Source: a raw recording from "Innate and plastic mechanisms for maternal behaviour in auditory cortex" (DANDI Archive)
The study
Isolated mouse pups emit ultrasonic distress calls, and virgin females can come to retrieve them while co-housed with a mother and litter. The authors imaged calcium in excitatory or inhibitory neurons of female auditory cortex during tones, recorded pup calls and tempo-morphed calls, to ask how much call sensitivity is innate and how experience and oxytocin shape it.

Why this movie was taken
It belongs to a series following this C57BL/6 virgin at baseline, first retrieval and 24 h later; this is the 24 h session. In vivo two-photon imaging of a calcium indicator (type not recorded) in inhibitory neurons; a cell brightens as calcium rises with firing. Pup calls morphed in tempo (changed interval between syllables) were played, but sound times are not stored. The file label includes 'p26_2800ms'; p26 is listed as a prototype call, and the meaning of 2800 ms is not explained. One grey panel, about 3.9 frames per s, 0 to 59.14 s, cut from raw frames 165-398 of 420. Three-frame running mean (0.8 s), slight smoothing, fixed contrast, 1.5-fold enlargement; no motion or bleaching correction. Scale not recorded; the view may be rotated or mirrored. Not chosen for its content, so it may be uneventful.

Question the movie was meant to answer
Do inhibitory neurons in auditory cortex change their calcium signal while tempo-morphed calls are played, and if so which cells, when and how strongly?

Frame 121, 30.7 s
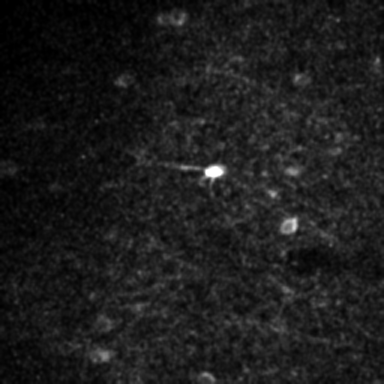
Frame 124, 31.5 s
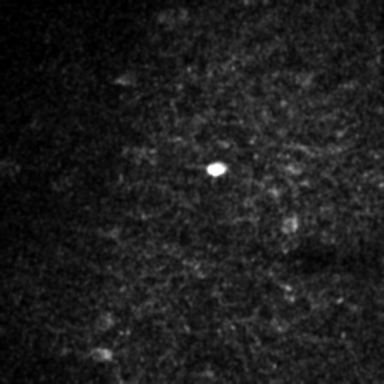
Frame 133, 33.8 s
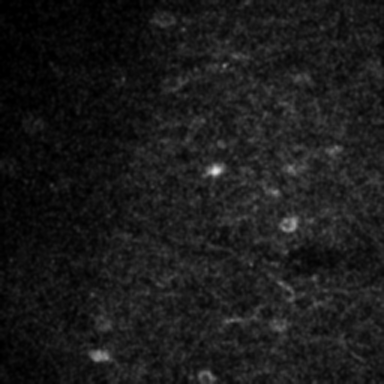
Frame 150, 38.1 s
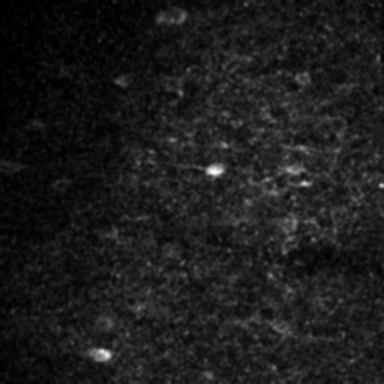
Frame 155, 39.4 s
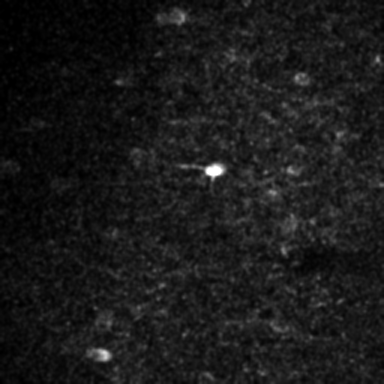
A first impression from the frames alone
A single cell fires a large isolated transient at a depth revisited from the start of the movie. Seen: the soma more than doubles between 33.8 and 35.3 s and clips, then loses most of the rise by about 37.6 s, while the neighbouring ring changes little. The oblique fibre beside the vessel and the sharp ring above the vessel are visible at 33.8 and 35.3 s and also around 0-3.3 s, so these frames probably share a similar depth. Across that shared depth the soma ranges from dim (0.0 and 33.8 s) to moderately bright (1.5-2.6 s) to strongly clipped (35.3 s). Inference: focus alone poorly explains this range, making it the strongest case for firing. One such event in a minute suggests a sparse response or spontaneous burst, and the 1.5-2.6 s brightening may be a smaller event in the same cell.

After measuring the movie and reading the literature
One inhibitory cell has one real calcium flare
One inhibitory nerve cell in a mouse's hearing cortex truly brightened about threefold for roughly three seconds, most likely a burst of firing, but nothing here shows that the pup calls caused it.

What is missing comes first. There is no depth stack, no unclipped raw data and no sound timing, so neither the depth control nor the cause can be closed. The claim I keep concerns one event in one cell: 1 of 11 structures measured.

One inhibitory soma near the lower edge brightens at 35.6 s. After registration and removal of the display gamma it rises from 859 to 2717 units in 1.8 s and is back at 1341 two seconds later. Its ring-shaped neighbour and the surrounding neuropil barely change.

The tissue moves here, so I asked what the cell looks like at the same depth at other times. With the cell's surroundings masked out, all eight best matches to the peak frame come from frames 1-14, as the first reader suspected. The soma is 2.6-3.1 times brighter than matched frames whichever of four match sizes is used, and ten of ten other structures stay at or below 1.45. A process beside it brightens beyond all 2000 random strips. A calcium rise, and so a burst of firing, is the likely reading. Against it: the matches are weak (r about 0.2), and whole-field components predict part of the event (up to 1927 of 2717), though they fail cross-validation.

Whether it is isolated stays open. The cell has other maxima, but of six I tested, only 11.0 s clearly exceeds its matched frames (about 2x), and 5.9 s is borderline. Most follow neuropil maxima, unlike this event. The reader's smaller event at 1.5-2.6 s is not supported. The starting trough at 33.8 s is ordinary for its depth, so the 'doubling' may include recovery from a focus dip.

In the one companion movie of this field, two of three peaks of the cell exceed matched frames, by 1.9-fold, both after neuropil rises.

Processing could not have made it: a three-frame mean spreads a one-frame spike over three frames, while this lasts eleven above half height. Clipping lowers it. The excerpt (raw frames 165-398 of 420) does limit any statement on how rare such events are.

All six movies have 20+80N raw frames, suggesting 20.5 s trials (my inference). The event does not recur at that interval, but no other cell is clearly periodic either, so this test lacks a positive control. A call response on one trial remains possible.

The nearest paper opened, PMC7318612, treats z-motion in interneuron imaging and notes that somata are affected little. Transients in single interneurons are established knowledge; nothing biological is new. The source paper could not be opened.

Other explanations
(1) Focus alone, about 10%: motion is present, and large-cell depth profiles are unknown; against it, the matched test above and PMC7318612, which notes that ~10 µm somata change relatively little over a few microns. (2) Mixed, about 40% within the real-calcium reading: one rise from about 32 s interrupted by a focus dip at 33.8 s, so peaks at 33.0, 35.6 and 38.7 s are one episode; only a depth stack could tell. (3) Reliable response to every call trial, about 15%: all six movies have 20+80N raw frames, suggesting 20.5 s trials (my inference). No comparable event one interval earlier or later; autocorrelation at lag 80 is -0.33. But this test has no positive control: no other cell or neuropil shows clear 80-frame periodicity, and different trials may carry different tempos. (4) Occasional or tempo-specific response, about 25%: the main peak (phase 45 of 80) and one 832 peak (49) are close, which speaks for it; the other 832 peaks (27, 61) do not; untestable without sound times. (5) Neighbour or neuropil contamination, under 5%: ring and neuropil nearly flat, though soma-neuropil r is 0.46 over the movie. (6) Processing: see full report, under 1%. Rivals 3 and 4 concern cause and overlap with the main reading.

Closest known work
Nearest opened: PMC7318612 (passages read), two-photon imaging of VIP interneuron boutons in visual cortex with axial-motion correction. Same: interneuron calcium signal versus z-motion. Differs: boutons, reference volume, running. Left as new: nothing biological; only this one cell's event. PMC8058405 (passages opened): running raises spontaneous and lowers evoked firing in auditory cortex; a possible state cause, but electrophysiology. PMC8387235 (passages opened): call responses in co-housed virgins by tetrodes and photometry, not inhibitory cells. PMC7677212 (tried, not openable). PMC5830453 (not opened; abstract only): auditory-cortex responses can be sparse and differ between neighbours.

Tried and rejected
Withdrawn from my first version: 'single-cell events are common in other mice' (many peak together, no depth control) and 'an active cell with many events' (of six other peaks depth-tested, one is clear and one borderline). Focus-only: disfavoured by matching with four match sizes; the regression was uninformative, not evidence against focus. Shear: a large-box sum still peaks at frame 140 (3.57x median; ring 1.24x). Trial locking: no recurrence, no positive control. Same cell at baseline: different field. Exact kinetics not trusted: decay constant 1.0-2.6 s depending on assumed baseline, with clipping and a 3-frame mean.

